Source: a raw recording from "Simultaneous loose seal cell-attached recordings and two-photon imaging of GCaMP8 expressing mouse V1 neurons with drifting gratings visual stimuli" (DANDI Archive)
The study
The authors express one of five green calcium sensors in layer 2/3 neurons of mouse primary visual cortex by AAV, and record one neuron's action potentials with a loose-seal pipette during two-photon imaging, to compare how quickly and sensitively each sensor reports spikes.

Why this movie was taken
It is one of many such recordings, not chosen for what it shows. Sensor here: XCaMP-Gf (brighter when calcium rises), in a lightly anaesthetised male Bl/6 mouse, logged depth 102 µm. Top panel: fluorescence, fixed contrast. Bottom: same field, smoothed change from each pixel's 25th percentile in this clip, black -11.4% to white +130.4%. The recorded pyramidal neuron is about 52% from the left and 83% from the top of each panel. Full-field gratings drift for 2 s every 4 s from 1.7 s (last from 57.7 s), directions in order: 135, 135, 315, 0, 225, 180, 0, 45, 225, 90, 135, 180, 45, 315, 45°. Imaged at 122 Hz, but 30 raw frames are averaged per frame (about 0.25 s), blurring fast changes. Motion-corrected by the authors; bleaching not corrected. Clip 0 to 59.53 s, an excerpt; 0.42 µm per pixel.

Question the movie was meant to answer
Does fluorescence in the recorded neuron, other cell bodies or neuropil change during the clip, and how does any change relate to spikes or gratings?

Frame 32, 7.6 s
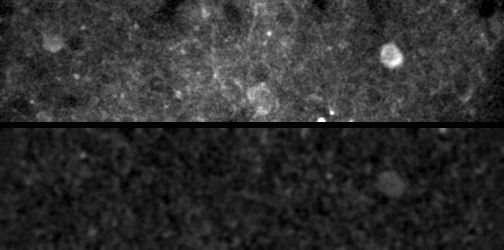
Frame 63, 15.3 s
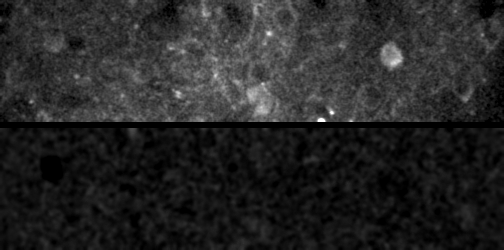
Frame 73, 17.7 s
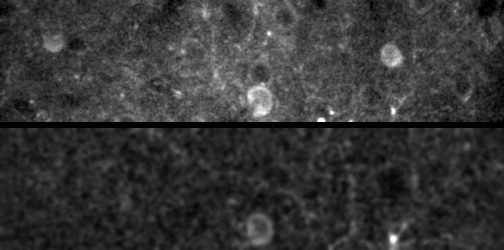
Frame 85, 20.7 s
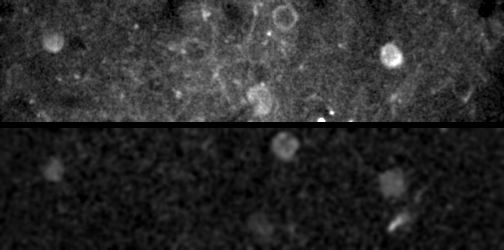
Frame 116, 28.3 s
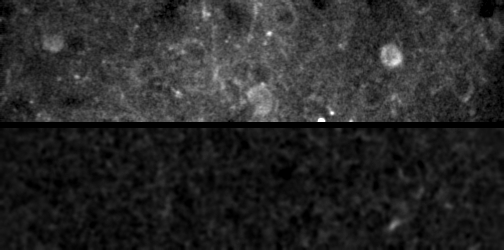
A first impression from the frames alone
The oblique process is active almost only between gratings. Seen in frames and notes: its clear events fall at 0.7-1.5, 4.7-4.9, 8.1-9.1, 13.5, 16.2-17.0, 20.2-21.6, 28.3, 36.2-36.7 and 52.4 s, all outside the 2 s gratings although gratings occupy about half the time. Only residual or weak signals near it appear in gratings (about 21.9, 29.8 and 39.1 s). The notes treated each event as spontaneous and did not state this common phase. Inference: the parent cell may be suppressed by contrast, released at stimulus offset, or active in a state that gratings interrupt. Suppressed-by-contrast responses are known in the mouse visual system. It also fires before the first grating and late in some gaps, and misses several later gaps, so a strict offset response is unlikely.

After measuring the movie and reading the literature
A neurite active mostly between grating presentations
In one minute of recording from an anaesthetised mouse's visual cortex, one small neuronal structure lit up in 9 of 15 grey gaps but in only 1 of 15 moving-stripe periods, mainly during the first half of the minute.

The test that matters most, repetition in the rest of this session, cannot be run on this excerpt, and the second half of the clip alone does not show the effect (3.9 points, p=0.26). What follows is limited to one structure in one minute.

A small oblique structure below a bright filled cell body was active in 9 of 15 grey gaps and 1 of 15 gratings (Fisher p=0.005). The single exception coincides with a field-wide flash. Over the whole clip the gap-minus-grating difference is 11.7 points and survives neuropil correction, block shuffling, cycle rotation and pairing (p 0.00025-0.004). My first region was drawn from the reader's event frames; a disc chosen without regard to phase gives 12.5 points (p=0.0008). Among 92 structures it is the most gap-biased (family-wise p=0.002).

Processing is an unlikely source. Averaging 30 raw frames blurs time by 0.25 s and makes event tails spill across grating borders, so it cannot create a 2 s phase preference but does limit latency. The baseline percentile shifts values equally in both phases. Motion is negligible and the field as a whole is brighter in gratings. Excerpting matters more: one minute was seen, and a chance cluster of early bouts remains possible.

Eight of 12 gap onsets fall 0.5-1.0 s after offset, but that window was chosen after looking, and early gap does not differ significantly from late gap (p=0.33). Offset-locking is therefore suggestive, and inseparable from a delay after onset. Direction does not explain the active gaps (p=0.20). Whether gratings suppress the cell or their end excites it is untested. Active-minus-quiet frames show a diffuse oval between the brightest segments, perhaps a cell body out of focus; its type is unknown.

Gap-preferring structures passed the same field-wide test in 3 of 5 other movies and post-offset locking in 2 of 5, but not in this mouse's other movie. One pipette neuron in another mouse fired 46 spikes in gaps and 5 in gratings.

The source paper's passages do not mention this. The nearest paper opened, PMC7591255, describes V1 VIP neurons suppressed by high-contrast gratings and active on grey; PMC4537103 describes late activity after flashes. What is left as new is only an unidentified neurite with this phase under light anaesthesia. I put a stimulus-linked cause at about 60%, chance at 22% and brain state at 15%.

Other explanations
1. Spontaneous bouts that happened to fall in gaps (about 22%). For: bias only significant in the first 30 s, inactive gaps, one clip, post hoc choice. Against: whole-clip p 0.00025-0.004 and family-wise 0.002.
2. Brain-state activity interrupted by gratings (about 15%). For: nearby filled body covaries (r 0.40). Against: that body has no significant phase (p=0.18), nor the left body or pipette cell. State was not measured.
3. Neuropil, motion or monitor-light artefact (about 3%). Field-wide signal is higher in gratings, frame shifts span 0.1 px and correlate weakly (r 0.14-0.18) with the trace.
4. A delayed response to grating onset rather than offset: cannot be separated, as every grating lasts 2 s.
5. Suppressed-by-contrast thalamic axon: less likely because the virus was injected in V1; not tested.

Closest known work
Nearest: PMC7591255 (opened by passages). Same: many mouse V1 VIP neurons are suppressed by high-contrast full-field gratings (2 s, 1 Hz) and active on grey; suppressed-by-contrast cells are put at 1-5%. Differs: awake mice, identified somata, 1 s gaps. Left as new: only a single unidentified neurite with such a phase under light anaesthesia, fading within a minute.
PMC4537103 (opened by passages): late V1 activity 0.4-2 s after a 17-50 ms grating flash. Same: delayed post-stimulus activity; differs: brief flashes, awake.
PMC12369306 (not opened; abstract opening): rebound after optogenetic inhibition in anaesthetised V1; different trigger.
PMC5519560 (opened by passages): V1 neuropil responses to gratings; nothing on offset neurites in passages shown.
PMC6098074 (opened by passages): calretinin neurons; no gap-active response in passages shown.
PMC4811935 (opened): no match for the terms.

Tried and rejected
Motion, neuropil and light leak as the source: not supported. Circular region choice: replaced by a phase-blind disc, same result. Repeated frames: none; clipping: the core never reaches white, and 0.4% of its pixels sit at the black floor. Direction dependence: not significant, p=0.20. Shared phase with filled body: not significant. Offset locking as a separate claim: direct test failed (p=0.33). Persistence into the second half: not shown (p=0.26). First reader's 'fires before the first grating': likely wrong, since the clip is an excerpt of continuous 4 s trials, though the earlier grating was not itself seen.

